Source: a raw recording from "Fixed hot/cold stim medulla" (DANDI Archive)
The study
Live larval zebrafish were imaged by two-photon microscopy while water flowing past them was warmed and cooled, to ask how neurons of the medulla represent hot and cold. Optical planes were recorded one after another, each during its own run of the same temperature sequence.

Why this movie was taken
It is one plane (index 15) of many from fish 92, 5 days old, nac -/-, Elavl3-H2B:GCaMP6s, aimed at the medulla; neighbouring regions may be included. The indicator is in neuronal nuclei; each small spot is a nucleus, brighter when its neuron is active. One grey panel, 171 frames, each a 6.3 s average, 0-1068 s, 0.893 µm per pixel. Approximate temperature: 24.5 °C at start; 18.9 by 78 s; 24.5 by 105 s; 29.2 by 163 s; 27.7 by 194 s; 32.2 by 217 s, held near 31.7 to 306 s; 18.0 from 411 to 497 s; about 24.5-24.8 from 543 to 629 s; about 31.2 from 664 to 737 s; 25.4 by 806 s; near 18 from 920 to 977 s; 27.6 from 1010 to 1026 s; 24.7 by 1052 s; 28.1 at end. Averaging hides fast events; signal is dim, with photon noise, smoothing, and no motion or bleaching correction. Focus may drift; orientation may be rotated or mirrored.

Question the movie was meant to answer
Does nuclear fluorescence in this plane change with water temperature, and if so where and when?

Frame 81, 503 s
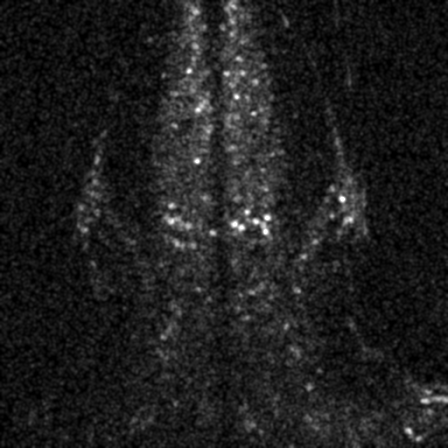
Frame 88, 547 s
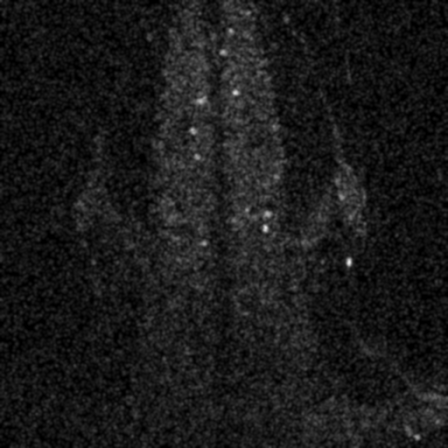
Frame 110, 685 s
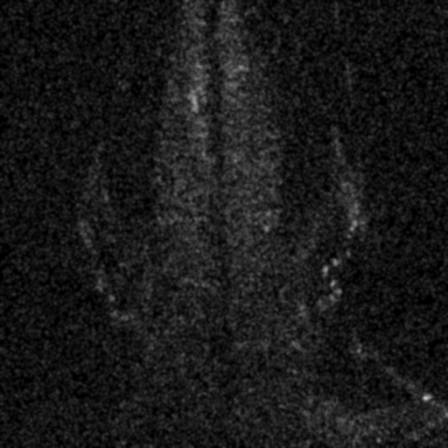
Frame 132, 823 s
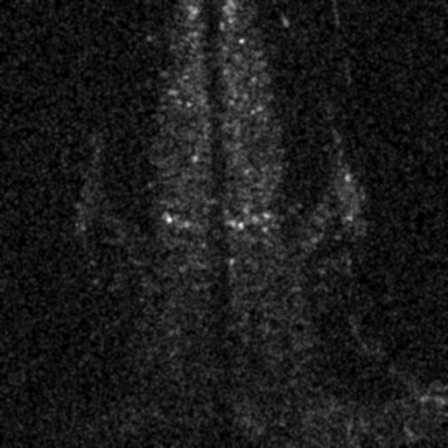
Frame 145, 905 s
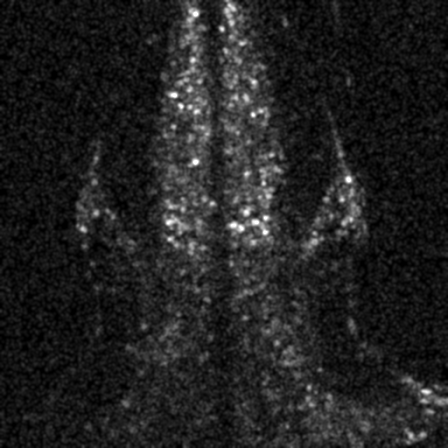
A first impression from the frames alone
A sparse, position-matched set of neurons is both last to fade in cold and first to light in the next cooling. Seen in frames: the nuclei left bright at 484-515 s, after most neighbours faded, are the mid-column nucleus, about five or six row cells including the close pair, and one nucleus in the lateral band. Nearly the same constellation in the same relative positions stands out at 880 s, near 23 °C, before the broad recruitment at 892-917 s. The notes name the row and the mid-column nucleus, but not the lateral nucleus or the match between persistence and early onset. Inference: these cells may have a warmer cold threshold and little adaptation, a tonic cool channel beside a larger phasic cold population. High indicator expression, or a plane shared by these two times, could give a similar picture.

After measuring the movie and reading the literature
A few hindbrain neurons track steady coolness
In one imaging plane of a larval zebrafish hindbrain, 9 of 274 cold-responsive neurons both stayed active through long cold spells and were active early in a later cooling, but several of them were already partly on at about 24 °C rather than being switched on first.

Tests that came out against the claim come first. Persistence through cold does not predict how much a nucleus brightens at the start of the next cooling in this movie (rho -0.01). The reverse comparison, second-hold persistence against onset in the first long cooling, is weak here (0.25) and near null in the five other movies. With a 24.8 °C baseline the relation is absent. Axial focus and a calcium-independent channel could not be tested.

The match the first reader saw is nevertheless real. Of the 20 brightest nuclei late in the cold, 13 are among the 20 brightest at 874-886 s, against one expected, and the close pair, the mid-column nucleus and the lateral-band nucleus are included. What it means is different. The pair and the mid-column nucleus were already on at 24-25 °C; only the lateral one starts low. The three already-on cells are dimmest in heat and follow temperature through the recording. They behave like reporters of the level of coolness. At least three row cells instead rise during or after heating, so the constellation is mixed.

Across 274 cold-responsive nuclei, most fade during the hold. Scaled to its own hot-to-cold range, persistence in the first hold goes with the level early in the later cooling (rho 0.33), mostly because persistent nuclei rest higher (0.41), and with a warmer later onset (0.57; medians 21.4 and 19.4 °C). Nine of 274 are early and persistent in both holds, against 1.6 expected; five of 250 remain after removing heat-driven nuclei. The level relation holds in four of five other movies, three of five without heat-driven nuclei, and in one of two other fish. Adaptation is a continuum with a tail, with no second group. The hot baseline was chosen after the first test failed.

Indicator expression helps decide which nuclei catch the eye but not why they dim in heat. The image moves up to 6 px with temperature; at matched lateral shift the pair and mid-column cell are still brighter at neutral than in heat, while the lateral cell is not. In the first long cooling the pair reached 40 % of maximum only at 18-20 °C, so a fixed warm threshold is not shown. Averaging and smoothing could hide bursts or mix touching nuclei but not create the match.

Seen: a few graded, persistent cool-active nuclei at one end of a range. Untested: cause, identity and whether they form a channel. Non-adapting and fast-adapting temperature neurons are known in flies (PMC10624821); what is left is the zebrafish medulla case and a weak, partly repeated relation.

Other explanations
1. Already-on resting activity rather than early recruitment: supported for the pair and mid-column cell, and for the population in this movie (resting rho 0.41, increment rho -0.01). It is compatible with graded cool tuning. About 60 % as the main cause of the 'first to light' appearance.
2. High indicator expression: raw resting level predicts raw level at 140-142 (rho 0.67), so it helps choose the visible cells; does not explain dimming in heat or range-normalised relations. About 8 % as whole explanation.
3. Temperature-locked focus change: image moves up to 6 px. Lateral position is stable through the hold while most cells fade; shift-matched comparison still shows dimming in heat for 3 of the 4 named cells. Axial focus itself and a calcium-independent channel could not be tested. Static-looking spots read 0.115 hot, 0.125 neutral, but 0.191 cold, which is against perfect stability. About 12 %.
4. Heat-ramping or rewarming cells: at least three row cells; removing all such cells leaves 5 of 250 early and tonic.
5. Motor or arousal state: no behaviour supplied; not testable.

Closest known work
PMC10624821 (opened at passages), nearest: in Drosophila, second-order thermosensory neurons range from non-adapting 'thermometer' cells, including TPN-II whose rate scales with absolute cold temperature, to fast-adapting ON cells. Same: level-coding versus adapting cells. Different: fly antennal pathway; the passages read do not relate persistence to onset temperature. Left as new: the zebrafish medulla setting and a weak, partly repeated link between persistence and activity at milder temperatures.
PMC13171105 (opened at passages): cold-selective lamina I projection neurons in mouse; no persistence-onset relation in passages read.
PMC8374708, PMC4843090: search abstracts only. No zebrafish medulla cold paper was retrieved, which is weak evidence of absence.

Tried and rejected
A 24.8 °C baseline gave no relation (rho -0.02). I replaced it with a hot baseline after seeing traces, a post hoc choice; the same definition was then run on the five other movies. Cooling increment gave no relation in the main movie, so 'first to light' was narrowed to 'already partly on'. Raw-brightness overlap alone is not proof. Row clustering of tonic cells (12 of 28 vs 41 of 246) is dropped because it includes heat-driven cells. A calcium-independent channel, axial-focus test and repeat of the same plane could not be run.
Processing: 6.3 s averaging, 1.3 px smoothing and display gamma cannot create a matched constellation 60 frames apart, and gamma was inverted; averaging hides bursts (so 'tonic' could be repeated bursts), and smoothing can mix touching nuclei.

